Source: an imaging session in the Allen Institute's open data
# Cells in mouse visual cortex that wait for two motions to disagree

In this column of primary visual cortex, one neuron in six responds best to a combination of two motions. A small patch of moving dots barely stirs such a cell. Nor does a whole screen of dots moving together. When the patch moves against the rest of the screen, the cell responds about eight times as strongly as to either.

These cells do not treat all disagreements alike. Seven times as many prefer a background sliding backward past the eye as prefer one sliding forward. Among them live more conventional direction-tuned cells, concentrated at middle depths, most of which respond better when patch and background agree than when they oppose. All of this comes from one session in one mouse.

## The system and the experiment

When an animal moves, the whole image moves on its retina. Something that moves independently gives itself away by differing from that flow. Primary visual cortex (V1) is well placed to make the comparison. Each of its neurons is driven from a small region of space, its receptive field, and is also influenced by a much wider surround. In the textbook account, a matching surround suppresses the cell and a differing surround relieves the suppression.

The mouse was a female of about eight months, head-fixed on a disc, with no task or reward. Her neurons, excitatory and inhibitory alike, carried the calcium indicator jGCaMP8s, targeted to the cell body. Two-photon imaging followed 3,326 cells for 69 minutes in eight stacked planes, each 400 µm wide, from 51 to 328 µm deep. Responses are given as percentage changes in fluorescence (ΔF/F).

Small gratings first revealed receptive fields in 60% of cells, and larger drifting gratings tested direction tuning. Then came 51 minutes of dots on a black screen, in one-second trials separated by half a second. The dots filled a central patch roughly 25° wide, or the whole screen, or both with different directions. The patch could take eight directions and the background around it four. Usually either all the dots or 60% of them moved together, and each condition appeared 22 times. Receptive fields clustered about 7° above the patch centre but scattered widely, and only a third were centred inside the patch.

I call rightward motion on the screen "backward", meaning from nose to tail, which assumes the usual placement of the screen before the right eye. Times allow for a one-second lag in the stimulus log.

## One cell in six responds to conflict

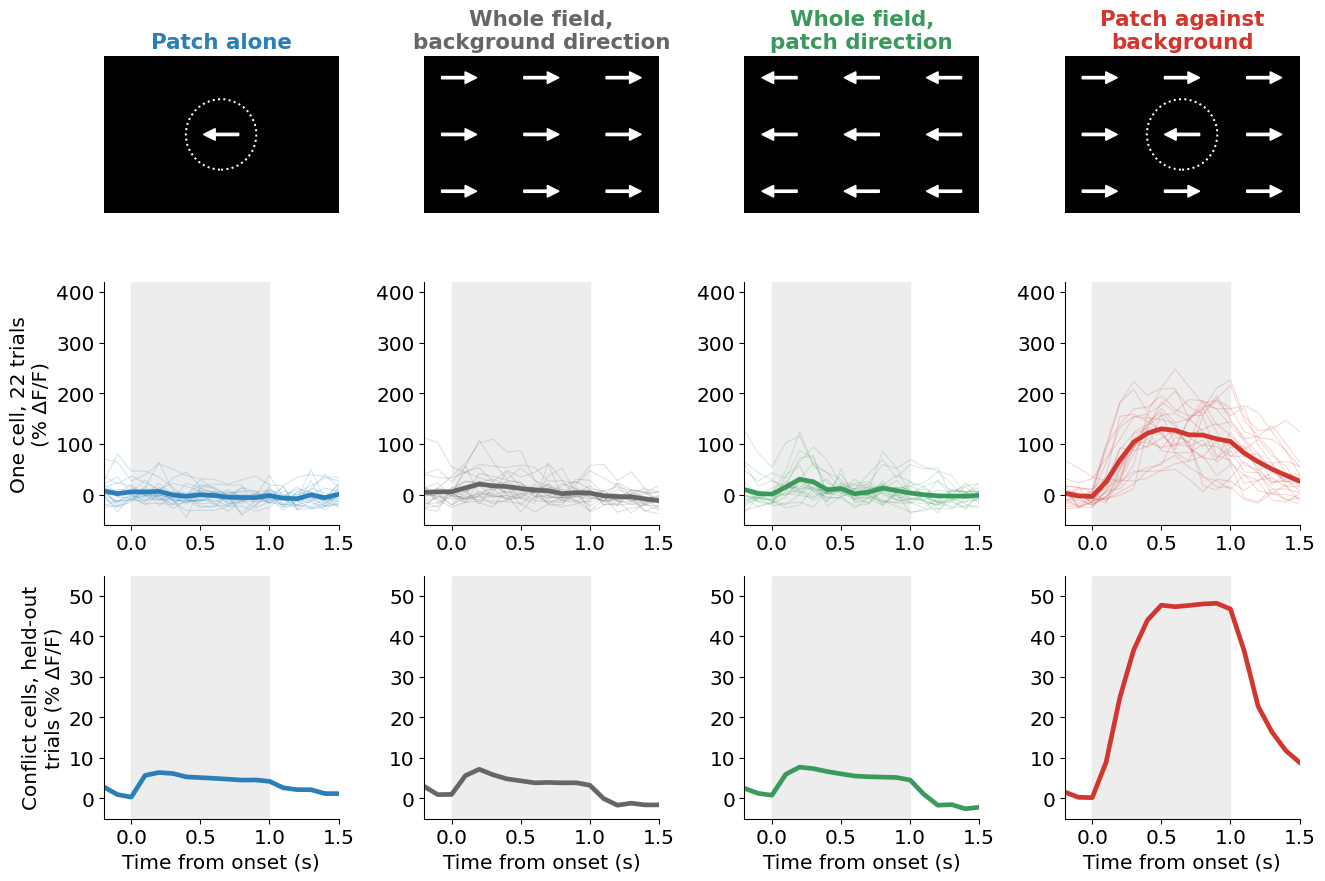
The figure shows four displays, one cell's responses to them, and the average of such cells. I call a neuron a conflict cell if some pairing of patch and background drove it clearly more than three comparisons: the patch alone, the whole field moving in the background's direction, and the whole field moving in the patch's direction. There were 562, or 17% of all cells (13 to 24% with a stricter or looser cut). Shuffled trials yielded about two.

The roughly 375 cells strong enough to be identified on half of the trials behaved the same way on the other half. There they gave 43% ΔF/F to their pairing and only 4 to 6% to the three comparisons, and 95% of them still favoured the pairing. Even their best patch or whole field, in any direction, produced only 13%. For 86% of conflict cells, the two motions in the best pairing differed by 135° or 180°. With only 60% of the dots moving together, the response fell to 28%, so it is graded with the strength of the motion.

Simple relief from surround suppression cannot be the whole explanation. The patch alone has no surround to suppress it, and it still fails to drive these cells. The background must supply excitation or remove standing inhibition. My guess is a coincidence between a local input and a wide-field input with opposite direction preferences. The background was never shown with an empty centre, however, so it might drive some cells by itself unless matching motion at the centre vetoes it. Most receptive fields also overlapped the patch's edge, so the trigger could be the border between the two motions.

Other work has found similar cells in the mouse superior colliculus, a midbrain centre for orienting. There, 24% of superficial excitatory neurons were silent to centre or surround gratings alone but responded to combinations (Barchini and colleagues, eLife, 2018). The share here is similar, though differently defined.

## The preferred conflicts are lopsided

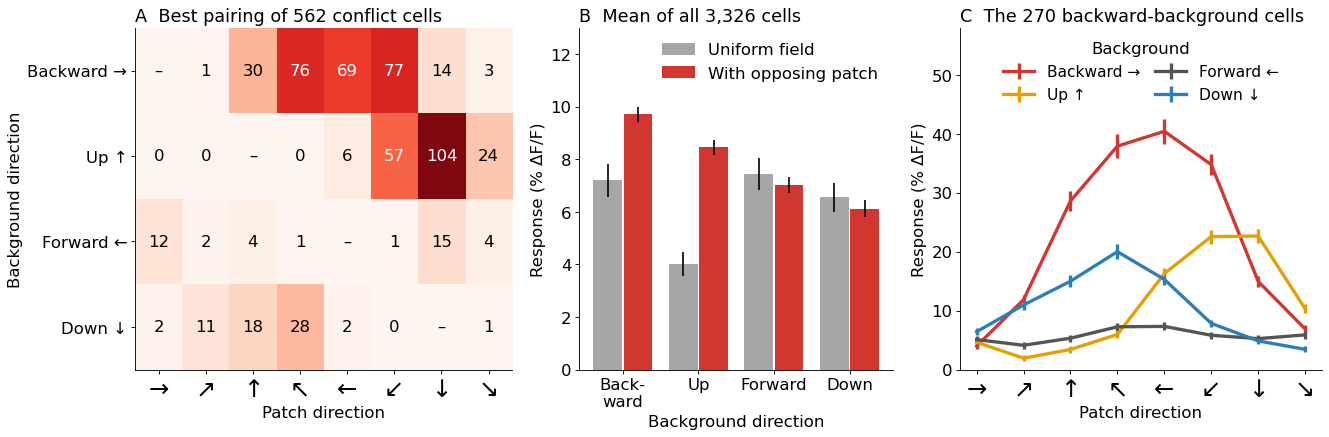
The four backgrounds appeared equally often, but they did not claim equal numbers of cells (panel A). A backward background was best for 270 conflict cells and an upward one for 191. Only 62 preferred a downward background and 39 a forward one. Taken relative to the background, the favoured patch motion pointed forward and slightly down. Its average lay within about 35° of forward in all eight planes. It was also much the same for cells with receptive fields to the left, to the right, above or below the patch centre.

The imbalance shows in the mean of all 3,326 cells, with no selection (panel B). Adding an opposing patch raised the response to a backward field from 7.2% to 9.7%, and to an upward field from 4.0% to 8.5%. It added nothing to a forward field (7.4% to 7.0%) or a downward one (6.5% to 6.1%).

Ordinary direction tuning does not explain the horizontal imbalance. For uniform fields, forward and backward were almost equally popular, with 454 and 413 cells. It may explain part of the vertical one: only 107 cells preferred an upward field, against 253 for a downward one, so a downward patch adds the more effective direction.

Backward flow is what the side of the eye sees when a mouse runs forward. Stationary things all slide backward, so something moving forward through that flow is likely to be moving by itself. My guess is that the circuit is biased toward detecting this event. One candidate for the background signal is the VIP class of interneurons, which release other cells from inhibition and prefer backward motion of low-contrast gratings, although high contrast suppresses them (Millman and colleagues, eLife, 2020). Cell types were not identified here, and this idea leaves the large upward group unexplained.

## The background changes which direction a cell prefers

A conflict cell's preferred patch direction is not fixed. Panel C follows the 270 cells that favour a backward background. On that background they preferred a patch moving roughly forward. On an upward background, their preference swung to about 60° below forward. On a downward background, it swung to about 45° above forward. On a forward background they hardly responded, whatever the patch did.

The swing occurred within individual cells. Between upward and downward backgrounds, the median cell's preference moved by 83°, and 84% of cells moved in the direction away from the background. Other direction-tuned cells moved by a median of 6° in the equivalent comparison.

This is what one expects of a cell that reports how the patch moves relative to its surroundings. A relative-motion description predicted responses on held-out trials with a median correlation of 0.74. A description based only on the angle between the two motions reached 0.41, so these are not general detectors of oddness.

The evidence stops short of true subtraction of velocities. A more flexible description, with fixed and separate preferences for patch and background, also reached 0.74, although it cannot produce the swing. A fixed preference for one patch direction, multiplied by a preference for disagreement, reached 0.70 and does produce it. Only one dot speed was shown, which limits how far these accounts can be separated.

## Direction tuning peaks in one band of depth

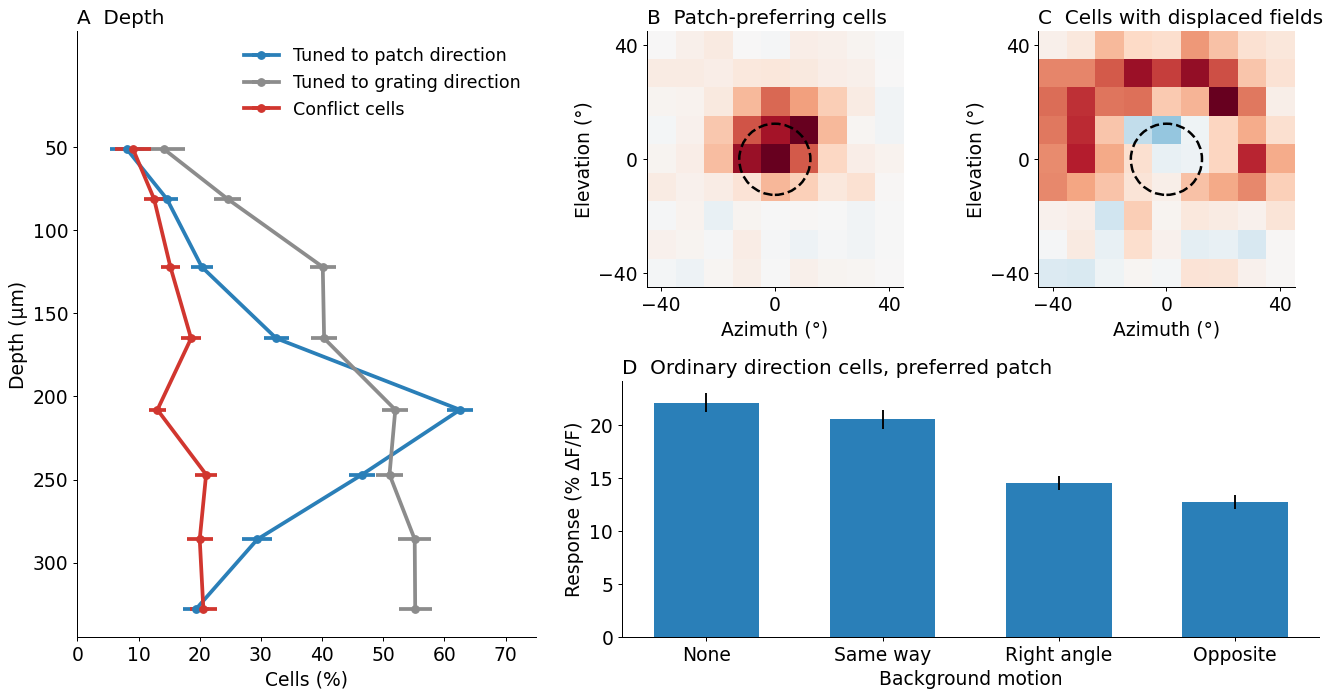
A third of all cells were tuned to the direction of the lone patch, in the sense that their responses differed reliably across the eight directions. They were very unevenly spread (panel A). They made up 20% of cells at 122 µm, 63% at 208 µm, 47% at 247 µm and 19% at 328 µm. From 300 cells at 208 µm, the patch's direction could be read correctly on 86% of single trials, where chance is 12.5%. The same number of cells at 122 or 328 µm gave 54% and 53%.

Poorer imaging at depth does not account for the decline, because tuning to gratings held at 51 to 55% from 208 µm downward. The peak also remained among cells whose receptive fields were centred on the patch. Conflict cells had no such peak. They formed 9% of the shallowest plane and 13 to 21% of each of the others.

Cell bodies in the band were about 88 µm² in cross-section, much like those just above but smaller than the 120 to 134 µm² in the two planes beneath. My guess is that the band lies at or near layer 4, the main target of the thalamus, and that its cells receive a strong local motion signal from there. The stated depths are shallow for layer 4, and no anatomy confirms this.

Direction-tuned cells outside the conflict group favoured agreement, in the band and elsewhere (panel D). In 696 such cells, the preferred patch evoked 22% ΔF/F alone and 21% within a field moving the same way. It evoked 15% with a background at right angles and 13% with an opposing one. Nearly two thirds of the cells did better with agreement than with opposition, including among those with well-centred receptive fields. They probably pool one direction over a region wider than the patch, while any moving background adds general inhibition.

This average depends on setting the conflict cells aside. With them included, matching and opposing backgrounds gave almost the same mean response, about 19%, because two opposite effects cancel. Agreement still won at 208 µm (26% against 18%), but opposition won at 247 µm (27% against 21%).

## A patch and a whole field recruit different cells

The lone patch covered a small part of the screen, yet it drove the column as hard as the whole field: 6.0% against 5.6% ΔF/F, once stray screen light is discounted. What changed was which cells were active. The patch was reliably better for 31% of cells and the whole field for 38%. Across cells, responses to the two correlated at only 0.31, compared with 0.99 for repeats of the patch. Inhibition that scales with total drive would produce such a nearly constant sum.

Patch-preferring cells had, on average, a compact receptive field on the patch (panel B above; red is excitation and the dashed circle is the approximate patch). But 454 cells, 23% of those with a mapped field, responded best more than 25° from the patch centre. Their weaker fields lay above and beside the patch, rarely below (panel C). The hole in that arc follows from how these cells were chosen, and its slight dip depends on subtracting surrounding fluorescence.

Conflict cells were at least as common among these displaced cells as among centred ones, 19% against 16%. The displaced fields show that the column receives excitation from well outside the patch, which conflict cells could use. In other work, feedback from higher visual areas gives V1 neurons a second, surrounding receptive field (Keller and colleagues, Nature, 2020). The same route could be at work here.

## Size arrives first, then direction, then conflict

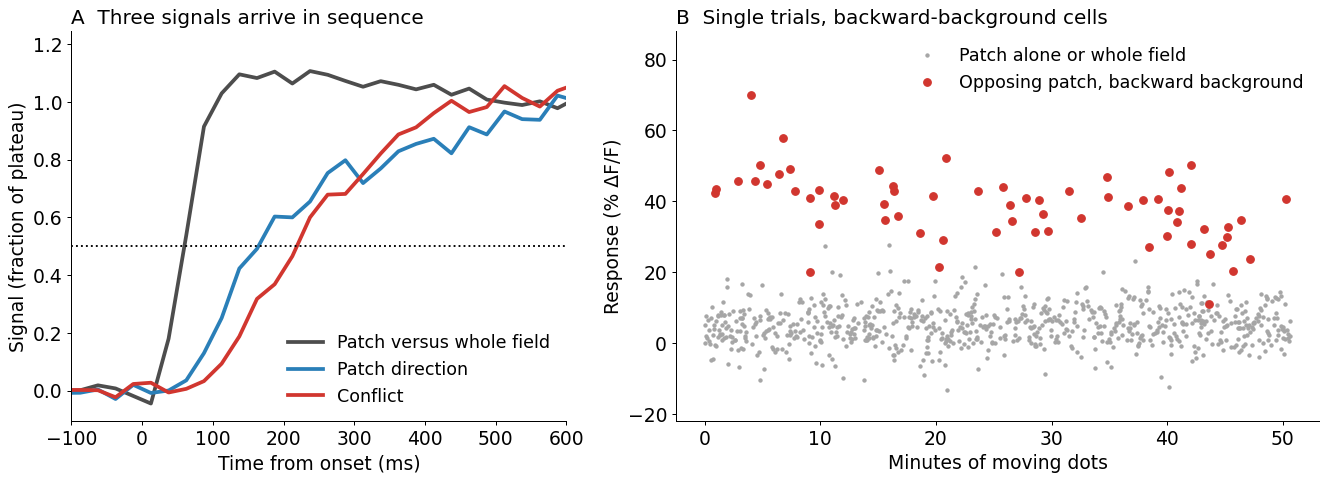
Three signals developed in sequence (panel A). Patch-preferring cells distinguished the patch from the whole field almost at once, reaching half of their final difference at about 60 ms. Direction-tuned cells reached half of their direction signal at about 165 ms. Conflict cells reached half of their extra response at about 220 ms. These are calcium signals averaged over different groups of cells, so their order is more trustworthy than their absolute values.

Suppression by a large field is thus present from the first response. Because the dots appear on black, it may reflect the sudden brightening rather than motion, and may be partly inherited from the retina or thalamus. The conflict signal trails direction by about 30 to 55 ms, depending on the comparison. That leaves time for local recurrent processing, for feedback, or for a route from the colliculus, which is known to influence V1 responses (Ahmadlou and colleagues, Nature Communications, 2018). A high firing threshold could also cause the delay. Shallow, middle and deep conflict cells reached the halfway point within about 30 ms of one another, too close to reveal a source.

## Preferences hold, but the largest group fades

Conflict responses did not need to build up during the session. The first presentation of each cell's pairing evoked 42% ΔF/F, against 44% over all presentations. As a group, the backward-background cells were dependable on single trials (panel B). On 65 of 66 trials with an opposing patch, they exceeded the level reached on only 1% of patch-alone and whole-field trials.

Preferences changed little. Conflict cells' response patterns correlated at 0.82 between the first and second halves of the dot period, close to the 0.85 between interleaved trials. Among cells tuned to whole-field direction, 84% kept their preference within 45° across halves, against 87% for interleaved trials.

Fluorescence in conflict cells held a plateau to the end of each trial, although the firing inferred from it fell by about half. Having seen the same background on the preceding trial changed their average response by only about 6% of its size.

Over the 51 minutes, however, the backward-background group weakened from 45% ΔF/F in the first ten minutes to 31% in the last ten. With 60% of the dots moving together, the fall was smaller and uncertain (27% to 23%). The other three conflict groups did not decline, nor did these same cells on vertical backgrounds, which argues against bleaching. Slow habituation of this one pathway is possible. So is a change in the mouse's behaviour that matters especially for backward flow.

## Few cells respond to nothing

Gratings alone, with only ten repeats per direction, would have left 672 cells, a fifth of the population, looking unresponsive: they had neither a mapped receptive field nor a detectable response to the drifting gratings. Of these, 112 were conflict cells. Some apparent silence in V1 is probably just the absence of the right combination of stimuli.

With the dots included, only 12 cells showed no detectable modulation by anything. That figure flatters the population, because 2,024 trials can reveal tiny effects, including ones from neighbouring tissue or screen light. For 36% of cells, even the best dot display evoked less than 10% ΔF/F on held-out trials. About 6% of cells were less active during both patch and whole field than in the dark gaps between them.

## What else could explain the conflict cells

The signal belongs to the cell bodies. In uncorrected fluorescence, their pairing raised the conflict cells by 22% and the surrounding mesh of axons and dendrites by 4.5%. That mesh shared the directional bias and could colour weak cells, but among the strongest responders backward backgrounds still outnumbered forward ones by 88 to 18. Stray screen light added about 1% ΔF/F to every full-screen display, uniform or conflicting. The focal planes drifted by less than 1 µm, and 36 possible duplicate cells are excluded.

Running, pupil size and eye position were not available, which is the main gap. A general startle or a movement of the brain fits poorly, since different cells in the same planes preferred different pairings. The conflict response also stayed near 40% ΔF/F whether the column's slowly varying activity was low, middling or high, though that is only an indirect measure of arousal.

Reflexive tracking of the background could change how the patch moves on the retina. In mice viewing with one eye, however, that reflex follows forward motion and barely follows backward motion (Liu and colleagues, Nature Communications, 2023). It is therefore an unlikely source of the largest, backward group. But mice track upward motion better than downward (Harris and Dunn, eLife, 2023), so eye movements could contribute to the upward group and to the lopsidedness.

This column carries two readings of the same scene. One set of cells reports which way things are moving and mostly favours a scene that agrees. Another reports, a little later, that one part is moving against the rest. Whether its bias for backward and upward backgrounds belongs to mice in general, to this part of the visual field, or to this animal needs other recordings.

